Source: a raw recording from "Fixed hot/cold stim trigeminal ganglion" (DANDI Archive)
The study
The authors use two-photon calcium imaging in larval zebrafish while flowing water is warmed and cooled in a fixed sequence. They target the trigeminal ganglion, which holds the somatosensory neurons of the head; the description also names the lateral hypothalamus.

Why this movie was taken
It is one of several planes (index 1) from fish 47, 6 days old, nac -/-; Elavl3-H2B:GCaMP6s, each with its own run of the sequence. It was not chosen for what it shows. Neuronal nuclei carry H2B:GCaMP6s, brighter when calcium rises. The file name says 'vglut', possibly an unlisted second label. Single panel aimed at the trigeminal ganglion; neighbouring brain and ganglia may be included, and no structure is labelled. 198 frames, 5.4 s each (13 raw frames averaged), 0-1073 s; 0.434 µm pixels, lightly smoothed, fixed contrast, possibly rotated or mirrored. Brief events are blurred. Motion and bleaching are uncorrected; sideways or depth shifts can mimic activity. Water (°C), with gradual changes: 25 at 0 s, 20.4 at 85 s, 25 at 115-142 s, 30.2 at 185 s, 33.1 at 230 s, 32 to 308 s, 20.7 at 420 s, 19.2 at 504 s, 24.8 at 558 s, 25.6 at 636 s, 31.2-31.5 at 673-741 s, 25.9 at 821 s, 24.5 at 880 s, 19.3 at 978 s, 26.8 at 1034 s, 27.6 at 1073 s.

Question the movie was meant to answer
Does nuclear fluorescence change with water temperature, and if so in which cells and when?

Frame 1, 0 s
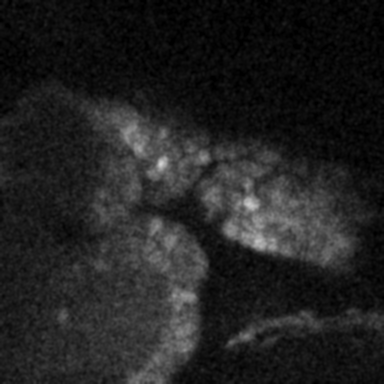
The larva's head is sampled here at the border between brain and peripheral ganglia. The compact mass of packed nuclei, separated from the brain by a dark cleft, is probably the trigeminal ganglion. A smaller cluster lies between it and the brain and may be part of the same ganglion or a neighbouring one. Across the cleft, the brain carries a rim of neuronal nuclei around a dimmer interior, as expected for neuropil and fibres when the indicator is confined to nuclei. The thin curved strip beyond the ganglion remains unidentified.

Trigeminal neurons send one axon branch to the skin of the head and another into the hindbrain. In other larval zebrafish work, some are excited by heating and others by cooling, partly through thermosensitive TRP channels. Firing admits calcium, which reaches the nucleus and brightens H2B:GCaMP6s with a lag of seconds. Repeated warming and cooling should therefore separate temperature-tuned neurons from slow drift.

At 25 °C, before the first cooling, most ganglion nuclei are moderately bright, while a few, including one in the interior and several along the edge facing the cleft, stand out. These may hold more calcium, but higher expression or better focus would look the same, so this frame serves only as the baseline.

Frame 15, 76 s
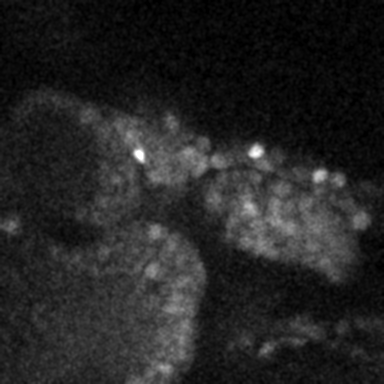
A few neurons along the ganglion's outer margin are becoming active as the water cools toward 20 °C, making them candidate cold-responsive cells. One marginal nucleus flares at 33-38 s, dims sharply by 43 s, then climbs again from 54 s and is intense at 76 s. A second, farther along the same edge, rises from about 54 s and is bright by 65 s. Nearby tissue barely moves during the first flare, so a calcium rise, probably from a burst of firing, is the likelier cause. The water had then cooled by less than 1 °C, so that flare may be spontaneous or touch-evoked, whereas the slower second rise in both cells does follow the cooling. One cooling cannot settle this, and slight depth drift may explain the fainter nuclei emerging beside them.

The packed interior shows no comparable rise, so any response is sparse. A thin dark seam sets part of this outer row apart, perhaps marking a distinct subgroup.

The intensely bright nucleus beside the brain appears as the plane shifts between 0 and 11 s and then stays steady, giving no sign of temperature tuning. That shift makes 11-27 s a better baseline than the 0 s frame I used.

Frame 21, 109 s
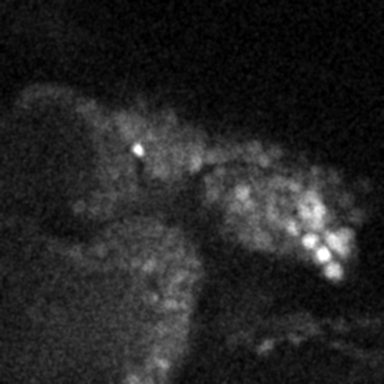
A tight group of roughly six to ten neurons at the end of the ganglion farthest from the brain switches on almost together between 103 and 109 s, as the water rewarms toward 25 °C. They may be sensing the warming itself, since the water is still no hotter than baseline. However, the brain edge and ganglion shift by a fraction of a micrometre in the same step, so a body movement exciting touch-sensitive neurons is an equally good explanation. The shift alone probably did not unveil them, because the rise is much larger and more local than the displacement. Repeat warmings should separate these possibilities.

Meanwhile the marginal candidate cold cell stays intense from 76 to 98 s, spanning the coldest water at about 85 s, and is dim by 103 s. That timing strengthens the case for cold tuning, although the second marginal cell and a brain nucleus fade over the same period, so depth drift probably contributes to the fall. The ganglion's interior is not silent, then, but its strong response comes outside the cooling phase.

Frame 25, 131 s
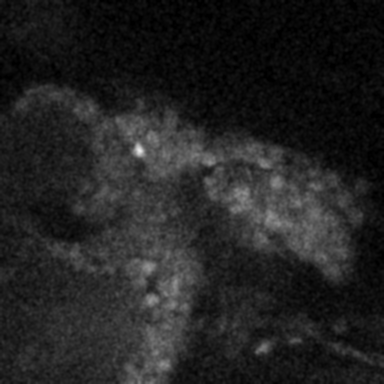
The far-end neurons have stopped responding. Their signal collapses between 109 and 114 s and reaches roughly the level of the surrounding ganglion by 120 s, as the water settles at 25 °C. Three edge nuclei are still faintly recognisable in place at 114 s, so their calcium probably did fall as firing stopped. However, the drop is fast for nuclear GCaMP6s, so a small focus change may have exaggerated it.

So brief a response does not suit cells reporting absolute temperature, since the water stays at 25 °C. It could still reflect warming itself, but a joint burst confined to the end of the ramp slightly favours touch or movement.

From 120 to 131 s, a few other ganglion nuclei emerge, but two brain nuclei and the curved strip sharpen alongside them, while the very bright nucleus beside the brain dims. Depth drift explains these changes better than new activity, and it makes the cells harder to follow into the coming heating.

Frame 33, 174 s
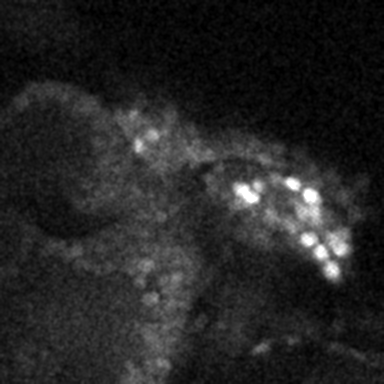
An interior ganglion neuron gives the clearest candidate heat response so far. It brightens sharply at 163 s, as the water passes 29 °C, and is still intense at 174 s; at 163-169 s the brain and most of the ganglion hold their 158 s appearance. Heat-sensitive channels, perhaps TRPV1, could be driving it, but a single ramp cannot exclude spontaneous firing.

The far-end group fires twice more, at 153 s near 27 °C and at 174 s near 30 °C. By 158 s it has already fallen back to faint nuclei at the same positions. The 174 s burst is the strongest yet and takes in two nuclei nearer the outer margin and two beside the interior cell. The brain changes little more than in ordinary steps, so a depth shift does not readily explain nuclei that appear together and vanish within about 5 s. These are more likely brief, synchronous calcium bursts, although the falls are fast for nuclear GCaMP6s and small focus changes may exaggerate them. Two bursts during this heating suggest that warmth makes them likelier. Since the first burst came near 24 °C, however, high temperature is not required, and movement exciting touch-sensitive cells remains possible.

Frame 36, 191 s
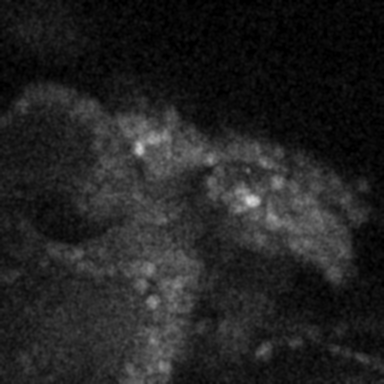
The interior ganglion neuron remains the best heat candidate. It has stayed bright from 163 to 185 s, including after its neighbours dropped at 180 s, and is fading by 191 s as the water stops warming at about 30 °C. A decline without appreciable cooling suggests a cell that reports warming and then adapts. However, other ganglion and brain nuclei sharpen in the same step, so depth drift may also contribute.

The far-end and marginal neurons of the 174 s burst nearly all lose their signal by 180 s, leaving faint nuclei at several of the same positions. The water is then at its warmest so far, so heat alone does not hold these cells active. The brain changes only modestly, so a real calcium fall at the end of a brief volley is the likelier main cause, though it is fast for nuclear GCaMP6s and a small depth change may exaggerate it. The nuclei beside the interior cell fade with this group, so they belong to the burst rather than to a sustained heat response.

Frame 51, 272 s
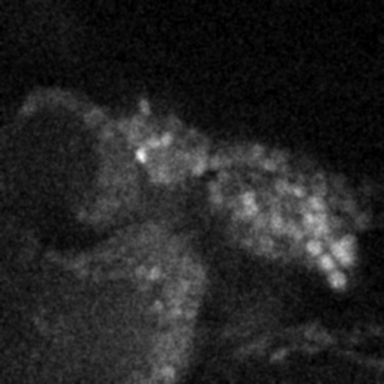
The far-end ganglion neurons fire a rapid train of separate bursts as the water climbs past 31 °C to the 32-33 °C plateau. The group is bright at 212-218, 229, 245, 261 and 272 s, but close to its surroundings at 223, 234-239, 250 and 266 s. The cells therefore do not stay active through the heat; they switch on together every 11-17 s. The brain changes far less than they do, so focus is not the main cause, although several onsets come with slightly larger tissue shifts than usual, as a body movement would produce. Heat could excite the cells directly, perhaps through channels such as TRPV1, or provoke repeated struggling that excites touch-sensitive neurons. Either would make bursts frequent without sustained firing, and the burst near 24 °C suggests the cells do not sense heat alone.

The interior candidate behaves differently. It is dim at 196-207 s, when the water has eased to about 29.5 °C, then stays bright from 212 to 239 s as the water climbs to 33 °C. A neighbour joins at 229-245 s, and both are faint by 250 s although the water is still above 32 °C. Two rises, each on warming, suggest an adapting cell that signals warming above roughly 29 °C. The brain shows no comparable rise, and focus has shifted again by 272 s.

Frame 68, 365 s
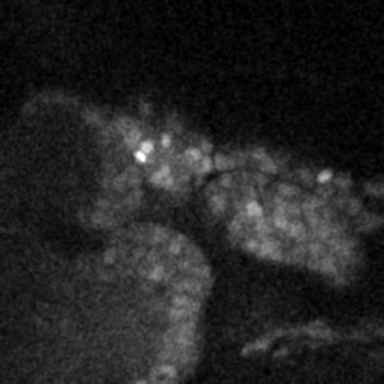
The far-end ganglion neurons keep bursting on the 32 °C plateau, but less often. After fading at 283-288 s they fire strongly together at 294 s, then only weakly at 310-315 s, and once more at 343 s, when the water is near 30 °C and already cooling. Between bursts they merge with their surroundings, and the brain barely changes across the 294 s burst, so the rises and falls are probably real calcium. Sparser bursts at a steady 32 °C could mean that the cells adapt, or that a struggling fish settles. The 343 s burst shows that rising temperature is not required.

As the water cools, different neurons emerge. A nucleus where the smaller cluster meets the ganglion flares at 332-337 s and again at 348-354 s. An outer-margin nucleus, probably the second cold candidate of the first cooling, is faint at 349 s and bright by 365 s, near 27 °C. If that rise is real, it reports falling temperature rather than absolute cold. However, the brain edge and curved strip sharpen by 365 s, so a focus shift may contribute, and probably helps reveal the new bright nuclei in the smaller cluster.

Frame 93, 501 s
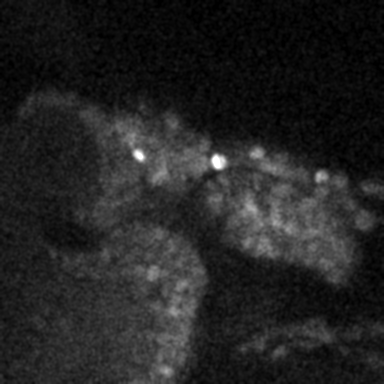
Cooling recruits a sparse set of neurons along the ganglion's outer margin and its junction with the smaller cluster, each with its own time course. A smaller-cluster neuron at the junction is intense by 387 s and fades from 458 s, once the water levels off near 20 °C. A mid-margin neuron is bright at 409-441 s and back near its surroundings by 452 s. A neuron beside the dark seam flares only at 398-403 s, and the marginal cell that led the first cooling fires again from 441 s. Brain nuclei look much the same from 387 to 436 s, so the rises in that span probably report calcium. The briefer responses suggest phasic cells that signal falling temperature or adapt.

Other marginal neurons respond more tonically: the one seen at 365 s stays bright, which strengthens its cold candidacy, and its neighbour is raised from 409 to 479 s. The far-end group fires no bursts. Zebrafish lack TRPM8, a main cold sensor of mammals (PMC4614861), so the transducer is uncertain.

By 490-501 s a junction neuron is bright in the coldest water, apparently at the place that flared at 332-354 s. It may respond both to falling temperature and to deep cold, or fire spontaneously. The brain and curved strip also change, so focus may explain some of the losses.

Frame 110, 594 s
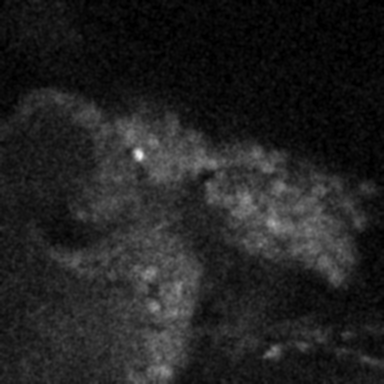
The cold-active neurons along the ganglion's outer margin fall quiet as the water rewarms. The tonic cell bright since 365 s and a marginal neighbour nearer the junction still stand out at 517 s, early in the ramp, but are near background by 534 s at roughly 22 °C. This fits loss of cold drive with warming and strengthens the tonic cell's cold candidacy. The brain edge changes mostly after 534 s, so a focus shift is not the whole explanation, though a second brain nucleus is already emerging by then. The junction neuron, bright from about 490 to 512 s, fades between 517 and 528 s as the water begins to warm. That timing fits cold drive too, though a spontaneous burst remains possible.

The far-end group fires no burst through 594 s, although the water regains 25 °C. Rewarming to 25 °C is therefore not enough to trigger it, and its flare at 103-109 s probably reflected touch or movement rather than warming itself, although this ramp was slower and the shifted plane may hide some cells.

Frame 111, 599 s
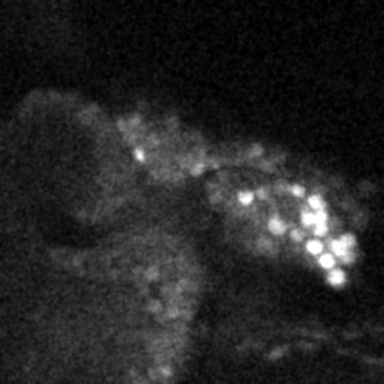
More than ten ganglion neurons fire almost together within one 5 s step, while the water sits near 25 °C and barely changes, so heat is an unlikely trigger. They form a dense group at the end farthest from the brain, joined by a few interior cells. Two of these interior nuclei were already visible at 594 s and brighten nearly in place, which points to a real calcium rise. The candidate cold cells along the outer margin and the brain show nothing comparable.

The brain and curved strip shift slightly and the ganglion's dark seam sharpens, as in the flare at 103-109 s. A focus change therefore probably adds to the contrast, but it also suggests a body movement that excited touch-sensitive or nociceptive neurons.

The far-end cells now burst at a steady 25 °C as well as in heat, so they are probably polymodal, and movement may have contributed to their train of bursts at 212-294 s. Spontaneous synchrony remains possible. The coming ramp to 31 °C will test whether heat makes the bursts more frequent, though activity left over from this one could confuse it.

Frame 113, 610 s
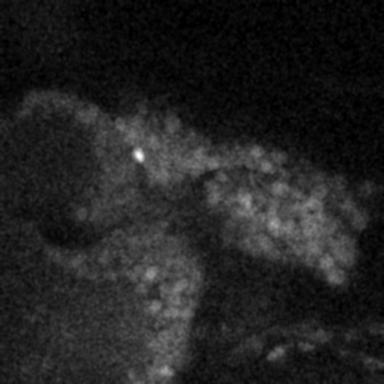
The ganglion's synchronous burst is ending, with the water still near 25 °C. By 605 s the interior neurons have dropped almost to their surroundings while the far-end group is dimmer but still prominent. The brain nuclei look much as they did at 599 s, so this first fall is probably a real calcium decline, as firing stops and pumps clear calcium. By 610 s the far-end group has nearly merged with the ganglion, leaving two faint nuclei at its tip. However, the brain nuclei and other ganglion nuclei sharpen in that step, so a depth shift probably exaggerates the second, steeper drop.

A shared onset and rapid decay at nearly constant temperature fit a brief common trigger, such as touch or movement, better than sustained thermal drive, though spontaneous synchrony is still possible. My concern about leftover activity now eases: the group is near background before the ramp to 31 °C, making that a cleaner test of heat sensitivity.

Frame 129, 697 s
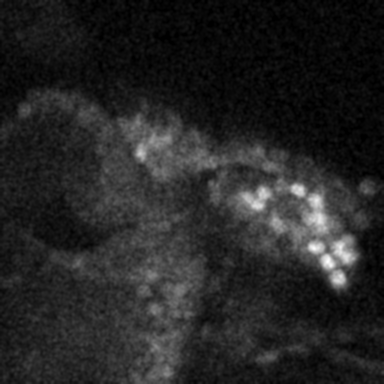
The second heating recruits an interior neuron first and the far-end group later. The interior neuron brightens at 643 s, near 27 °C, while the brain looks much as it did at 637 s. Apart from a gap at 659 s it stays intense to 686 s and is dim by 692 s, although the water stays near 31 °C. It is probably the interior heat candidate from the first heating, so its repeated rise on warming and decline on the plateau strengthen the case for an adapting, warming-sensitive cell.

The far-end group fires a moderate burst at 659-664 s, near 30 °C, is quiet from 670 to 692 s, then fires a stronger one at 697 s with more than ten neurons, including interior neighbours. Bursts at 30-31 °C, after none at 615-654 s, fit heat sensitivity, but the silence early on the plateau argues against a simple temperature threshold. Heat-evoked movement exciting polymodal cells fits both. The interior cell's disappearance for a single frame at the 659 s burst is too fast for calcium alone, so the tissue probably moved in depth then. The brain blurs by 697 s, so a focus shift may add contrast.

An outer-margin neuron flares at 626-631 s, near 25 °C, at the place of the tonic cold candidate; that flare is probably spontaneous or touch-evoked.

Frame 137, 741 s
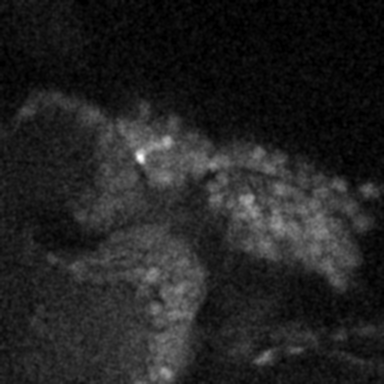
The far-end ganglion neurons fall silent while the water is still near 31 °C, so heat alone does not sustain their firing. The group is intense at 697-703 s, has almost merged with the surrounding ganglion by 708 s, and stays quiet through 741 s. The main brain nuclei look similar across the drop, so calcium probably fell, although the change is fast for nuclear GCaMP6s and a small depth change may exaggerate it.

This brief burst has the same form as those near 25 °C and those at 32-33 °C, each lasting one or two frames; what differs is how often they come. Here there were two bursts in about 80 s of water at 30-31 °C, against six in about 80 s near 32 °C in the first heating. The cells or the fish may have habituated, or only slightly hotter water may provoke frequent bursts. Movement exciting polymodal cells fits either case.

The interior heat candidate flares again at 703 s while its immediate neighbours dim, and has fallen by 708 s, suggesting independent firing. By 741 s the brain edge and curved strip sharpen, so focus probably explains the ganglion's clearer nuclei.

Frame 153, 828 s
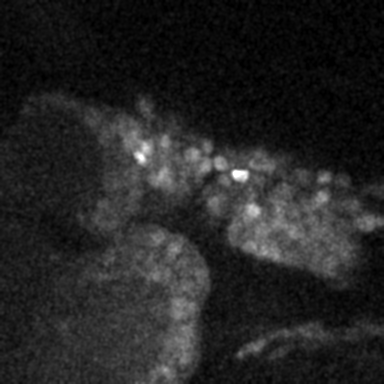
The far-end ganglion neurons fire one more strong burst at 746 s, on the last of the 31 °C plateau, with an interior cell beside them. The burst fades through 751 s, and after a weak echo at 768 s the group falls quiet as the water cools.

Cooling again recruits sparse neurons along the outer margin and the junction with the smaller cluster, while the water is still above 25 °C. They therefore probably signal falling temperature rather than absolute cold. A smaller-cluster neuron at the junction is bright by 795-801 s, peaks near 812 s and is dimmer by 828 s; it sits where the junction cell of the first long cooling was, so it is probably the same neuron. By 812 s a neuron beside the dark seam and a pair near the outer margin, one at the place of the tonic cold candidate, have switched on; the pair fades by 828 s while the seam neuron, after a dip, becomes intense. The brain and curved strip look similar from 801 to 828 s, which favours real calcium rises, although a focus shift before 801 s may help reveal some cells.

An interior nucleus stands out despite the cooling. A similar nucleus was visible at 0 s and through the first long cooling, at about half the strength of the heat candidate's flares, so the returning plane probably explains it better than heat-driven firing.

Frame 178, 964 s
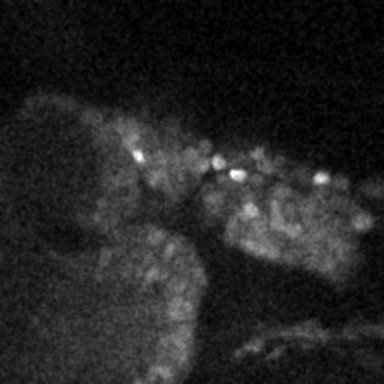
Continued cooling activates ganglion neurons in sequence rather than as one population. An outer-margin neuron, probably the one that led the first cooling, is bright at 850-871 s, near 25 °C, but near background by 877 s. As cooling steepens, a junction neuron beside the seam cell becomes intense by 888 s and then waxes and wanes, dipping at 915-920 s and bright again at 926-937 s. A smaller-cluster junction neuron is intense at 915-937 s and near its surroundings by 953 s. A marginal neuron toward the far end flares only at 893-904 s. The briefest of these suggest phasic, adapting cells with different thresholds, though spontaneous bursts remain possible.

The seam neuron stays bright from about 26 to 20 °C, a more tonic pattern, so my falling-temperature reading may not cover every cell. The marginal neuron at the place of the tonic cold candidate rises from about 931 s and is intense by 953-964 s, adding to its cold record. Brain focus shifts modestly, but too little to explain these single-cell flares.

The far-end group stays quiet apart from a faint rise at 877 s. The interior nucleus dims at 871 s but stands out again near 20 °C, as it did in similar planes before, so it says little about heat tuning.

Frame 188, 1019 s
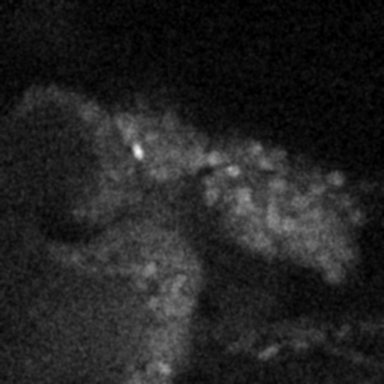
The last cold-active neurons of the ganglion shut down one after another as the water rewarms from about 19 °C toward 25 °C. The seam neuron fades gradually, still bright at 991-996 s and only slightly above its neighbours by 1019 s. It had switched on near 26 °C and is halfway down near 24 °C, which looks like tonic cold drive. However, in the previous long cooling, with the brain in a closely matching plane, a nucleus here flared only at 398-403 s and was quiet near 20 °C, so it is not a reliable cold sensor.

Other neurons end sooner. The junction neuron peaks again at 975-980 s, around the coldest water, but is faint by 991 s. A neuron at the far-end tip stays bright until 991 s, then fades by 1008 s. A marginal neuron brightens at 1002 s, after rewarming began, so it may be spontaneous. Brain nuclei and the curved strip change between 991 and 1002 s, so focus probably sharpens some of these steps.

The marginal cold candidate intense at 964 s is lost by 969 s, before the coldest point. It may have adapted or left focus, but it does not simply report how cold the water is. The far-end group stays quiet.

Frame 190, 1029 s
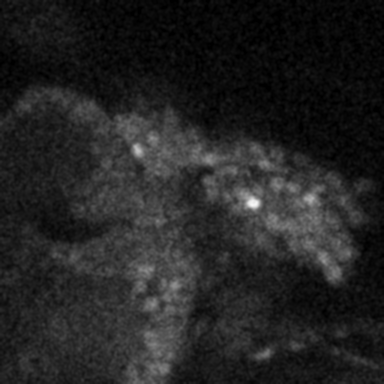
The far-end ganglion neurons fire in another brief, nearly synchronous burst, this time during rewarming at about 25-26 °C. Roughly eight to ten nuclei jump from near background to intense at 1024 s in their usual places, and the main brain nuclei remain recognisable, so the rise is probably real calcium. A junction neuron brightens with them. The brain image does change more than in most steps, which points to a body movement.

Like the burst at 103-109 s, this one falls on a fairly quick rewarming, so I give warming itself some weight again, although the 599 s burst came at almost steady temperature. None occurred during the long spells below 24 °C, so warmth probably favours them. A movement or touch exciting polymodal cells still explains them all most simply.

By 1029 s the group has almost merged with its surroundings. Firing probably stopped, but brain nuclei and the curved strip shift in that step, so a focus change likely exaggerates a fall this fast. One interior neuron alone is intense at 1029 s, near 26 °C. It lies where the heat candidate flared in both heatings, so it is probably responding to this third warming, though the shift may help reveal it.

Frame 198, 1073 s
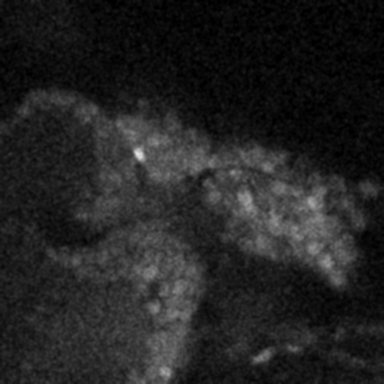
The far-end ganglion neurons fire together once more as the water, after easing to 26 °C, warms again toward 27.6 °C. They are near background at 1062 s, but about six to eight nuclei are bright by 1068 s, along with one outer-margin neuron near the junction. The burst comes 44 s after the last one and again on a warming phase, so warming may help trigger it, but movement, touch or spontaneous synchrony fit as well. The ganglion's seam and brain edge sharpen at onset, so a focus shift may add contrast. By 1073 s the group has faded while the brain looks much as at 1068 s, so calcium probably fell, though fast for a nuclear indicator.

The interior neuron peaks at 1035 s, when the water is near 27 °C, and is lost by 1046 s as the water eases. It does so without the group, which supports its separate role as an adapting warming-sensitive cell. An outlying neuron beyond the margin is bright at 1046-1057 s only.

Overall, some sparse marginal and junction cells plausibly follow cooling, and one interior cell plausibly follows warming; heat tuning of the far-end group remains unproven.

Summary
Trigeminal neurons carry temperature and touch signals from the head's skin to the hindbrain. Here, small and partly distinct sets of neurons in the probable ganglion brighten while the rest stays near baseline, and the brain shows no convincing thermal response.

During the coolings (about 54-98, 332-522 and 795-991 s), neurons along the outer margin and the junction with the smaller cluster rise one after another, several at the same places each time. Some flare briefly; others stay bright for a minute or more and fade around rewarming.

An interior neuron brightens on warming above about 26-29 °C (163-185, 212-239, 643-686 and 1029-1040 s) and falls quiet on hot plateaus.

The far-end group never stays active. It fires about 16 synchronous bursts, each one or two frames long: none in about 350 s below 24 °C, five in about 380 s at 24-28 °C and eleven in about 350 s above 28 °C. Six come at 212-294 s.

Focus drifts through the run: 398-425 and 828-965 s share one plane, while 191, 594 and 1073 s roughly share another.

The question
Yes, in a few cells, with limits. For cooling, the best case is an outer-margin neuron that brightens in all three coolings and fades by about 534 s on rewarming. It also flares at 626 s near 25 °C and is lost at 969 s before the coldest point, so it does not simply report temperature. The seam neuron is weaker evidence: it is bright for minutes in the last cooling but only at 398-403 s in the one before, in a matching plane.

For heating, the interior neuron is the best case. It is bright on separate warmings and quiet at 594 and 1073 s in a similar plane, so focus alone does not explain it. The far-end bursts become commoner in warm water but are not locked to temperature. In two other planes of this fish, far-end cells also burst briefly, at other times and even near 21-24 °C. Focus partly follows the temperature sequence, so some losses and onsets remain uncertain.

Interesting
1. Far-end neurons burst together, more often when warm. They may share a skin territory or be polymodal cells excited by movement, with heat making the fish struggle; several bursts come with slightly larger tissue shifts. I am sure of the bursts, unsure of the cause. Tail tracking, paralysis and local touch would test it.

2. Cold-active neurons sit mainly at the margin and junction, and include brief and longer responders. This could mean separate channels for temperature change and absolute cold, arranged by position. Confidence is moderate for sparse cooling responses, low for two classes or a map. Registered volumetric imaging with cooling steps of varied speed and depth would test it, and mutants could then identify the transducer.

3. One interior neuron follows warming and adapts within about a minute, unlike the bursting group. It may signal rate of warming above a threshold; confidence is moderate, since it is one cell. Ramps of different speed from different starting temperatures, with movement recorded, would separate rate from threshold.

